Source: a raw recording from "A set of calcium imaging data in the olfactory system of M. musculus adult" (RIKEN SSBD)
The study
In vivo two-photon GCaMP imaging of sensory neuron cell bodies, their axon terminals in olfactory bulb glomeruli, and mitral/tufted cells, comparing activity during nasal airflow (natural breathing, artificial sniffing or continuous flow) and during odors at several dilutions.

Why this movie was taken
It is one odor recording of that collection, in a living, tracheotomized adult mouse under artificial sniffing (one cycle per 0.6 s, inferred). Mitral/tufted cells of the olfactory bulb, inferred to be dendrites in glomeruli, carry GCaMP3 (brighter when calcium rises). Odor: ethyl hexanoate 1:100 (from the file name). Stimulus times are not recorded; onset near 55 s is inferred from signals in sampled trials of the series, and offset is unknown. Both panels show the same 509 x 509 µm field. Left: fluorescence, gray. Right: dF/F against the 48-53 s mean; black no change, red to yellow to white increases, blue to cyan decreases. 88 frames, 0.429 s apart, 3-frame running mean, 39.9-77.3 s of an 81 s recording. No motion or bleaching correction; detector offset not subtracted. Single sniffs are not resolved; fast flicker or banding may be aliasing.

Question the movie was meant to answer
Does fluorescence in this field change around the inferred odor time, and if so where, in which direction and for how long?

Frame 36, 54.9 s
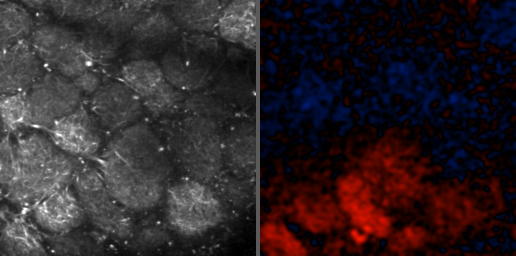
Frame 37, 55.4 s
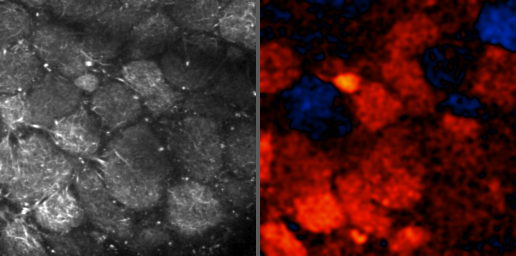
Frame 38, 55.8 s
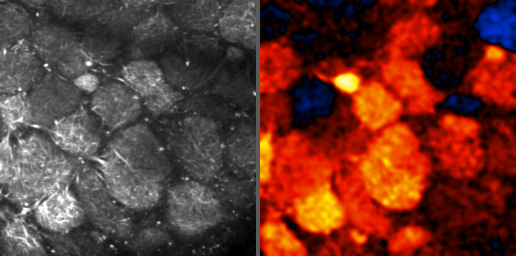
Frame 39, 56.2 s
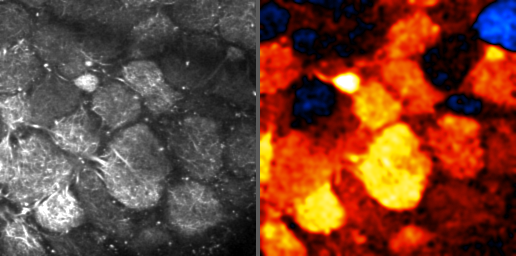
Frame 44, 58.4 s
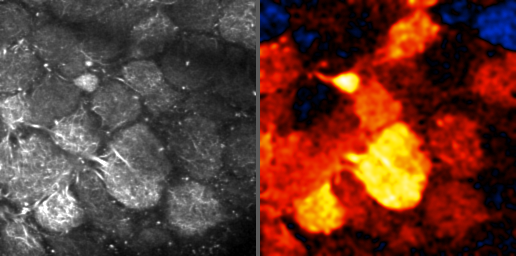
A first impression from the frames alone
Post-odor risers fill the gaps left in the onset excitation map. Seen: at 55.4-56.7 s these territories are at or slightly below reference among excited neighbors, and at 67.8-71.7 s they are raised, while the elongated glomerulus and several other odor-excited tufts sit below rest. The two maps look partly like negatives of each other. My notes treated each OFF rise alone and doubted earlier suppression. Inference: weak odor-period inhibition, masked by neuropil light, may be released at offset, or excitability may be redistributed laterally. The large dim glomerulus was already low at 54.9 s, and some excited tufts (central, large left) do not invert.

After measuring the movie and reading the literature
Glomeruli skipped by odor light up afterwards
In one mouse, 8 of 9 smell-processing units that an odor left unexcited brightened once the odor seemed to end, while 10 of 19 excited ones fell below rest; it recurs in three trials, but a similar inversion is already published.

What could not be tested comes first: no blank, dose-series or sensory-axon recording was offered, and stimulus times are not recorded. So the cause of the pattern is open, and the odor's end near 67 s is inferred. The one mechanism test that could be run, whether more suppressed glomeruli rise more afterwards, came out against simple release from inhibition.

The observation itself is real. In three trials of one field in one mouse, 8 of 9 regions left unexcited early in the odor are up by more than 5% just after its apparent end, against 6 of 19 excited regions; 10 of the 19 excited regions fall below rest. The dim left, dim upper-right and small right-hand territories go from -9 to +3% early to +19 to +35% afterwards; the top territory reaches +43 to +50%. The elongated, central and bottom-left glomeruli go from +41 to +71% to -14 to -30%. The two maps correlate at about -0.7 by region, within and between trials, and -0.51 by pixel, lower than all 300 shifted maps. A different reference period, merged regions and jittered outlines leave this at -0.64 to -0.72. Drift, duplicate frames and saturation are negligible, and a three-frame running mean cannot create it.

It is a partial inversion. After neuropil subtraction the count is 9 of 14 against 4 of 14. ON and OFF patterns are close to orthogonal, 93-107 degrees, and six excited regions rise instead of falling.

The interpretation is weaker. Two glomeruli were clearly suppressed during odor, and the dim left one in two of three trials; most other risers were not. The deepest-suppressed glomerulus rose among the least, and among the nine unexcited regions the less suppressed rose more, even after subtraction. Square tiles gave the opposite sign, so this is not settled. The aliased sniff rhythm fell in 8 of 9 unexcited regions, but the effect vanished after subtraction. Release, active recruitment, sensory-level inhibition and odor washout all remain possible.

The phenomenon is known. A 2026 paper that I opened (PMC13066794) reports anticorrelated ON and OFF responses in mitral/tufted glomeruli of awake mice. What remains here is the condition: an apparently fixed artificial sniff, under which offset sniff bursts, a known cause of apparent offset responses in awake mice, are not expected. The source paper could not be read, so its Figure S4 may already show this.

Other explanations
1. Active post-odor recruitment (cortical feedback or lateral disinhibition at offset) rather than rebound. For: most risers had no reliable earlier drop; 4 of the 10 risers timed remain at +10 to +31% at about 76-77 s. Against: some did drop; the other 6 are back to 5% or less. No direct test. Probability 0.3.

2. Falling odor concentration frees high-affinity glomeruli from strong-dose inhibition (non-monotonic dose responses). For: 2 ROIs (small top tuft D3, top-right neighbor Y) show a brief onset transient, low fluorescence, then a rise. Against: the other unexcited ROIs show no onset transient. Needs a dose series. Probability 0.15.

3. Inhibition of sensory input and its release (mitral/tufted suppression nearly always accompanied suppressed glutamate input, a check abstract). Not testable here. Probability 0.15, overlapping with release.

4. Airflow or valve change at offset. For: sniff-rhythmic glomeruli N, G and T dip briefly at about 67.4-67.8 s. Against: glomerulus-specific and seconds long. No blank trial. Probability 0.1.

5. Motion, bleaching, display or averaging artefact. Drift is at most 0.4 px, no duplicate frames, about 0.1% saturated; the gray panel agrees with the color map. The 3-frame running mean blurs times by about 0.4 s and weakens the sniff alias, but cannot make seconds-long opposite-sign changes. The excerpt (39.9-77.3 s) hides the true baseline start and the end of recovery. Moving F0 to 40-47 s keeps rho at -0.64 to -0.67. Baseline control frames vs post give -0.08,-0.15,-0.31, weaker than about -0.52 but not zero, so slow drift may contribute a little in trial 3. Single-plane scan, no projection. Probability under 0.03.

6. Scattered neuropil light: may hide or fake weak odor-period changes and lowers the count after subtraction (9 of 14 vs 4 of 14); it does not explain bordered post-odor rises.

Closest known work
Nearest: PMC13066794 (opened; iScience 2026). Awake head-fixed Thy1-GCaMP6f mice, mitral/tufted dendrites in glomeruli, plus locust projection neurons. ON and OFF responses nearly mutually exclusive and anticorrelated ('inverted odor afterimage'), mouse median angle 123.8 deg (n=28); rebound after suppression mentioned. Same: cell type, compartment, inverted OFF map. Differs: here one tracheotomized mouse with inferred fixed artificial sniffing, GCaMP3, about 12 s odor (inferred), ethyl hexanoate, weaker inversion (93-107 deg). Left as new: only the fixed-sniff condition and the lack of scaling between suppression and rise.

PMC5457525 (abstract only): distinct ON and OFF ensembles in insect antennal lobe.

PMC8059884 (passages): mitral/tufted suppression mirrors suppressed glutamate input.

PMC11908152 (passages): suppressed and non-monotonic mitral/tufted glomeruli; no OFF map in passages read.

PMC3610170 (passages): in awake mice, offset responses can come from sniff bursts.

PMC3578271 (abstract only): juxtaglomerular neurons code odor offset.

PMC4219419 (opened with search words, no match); PMC7335155 (passages; sensory-neuron antagonism, not offset).

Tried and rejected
- Neuropil coefficients 0-1: overall rho stays -0.69 to -0.72, but early vs post within unexcited ROIs moves from +0.17 to -0.40.
- Core vs edge of risers, looking for scatter from neighbors: no consistent core dip.
- Sniff-alias amplitude as a suppression readout: suggestive raw, lost after subtraction.
- Tiles instead of ROIs: same overall inversion, conflicting within-class sign.
- Excited ROIs alone: rho -0.41, p=0.08 raw; -0.46, p=0.04 subtracted.
- Other cut-offs, F0 window, merged top-left ROIs, ROI jitter: overall inversion holds; the count weakens after neuropil subtraction.

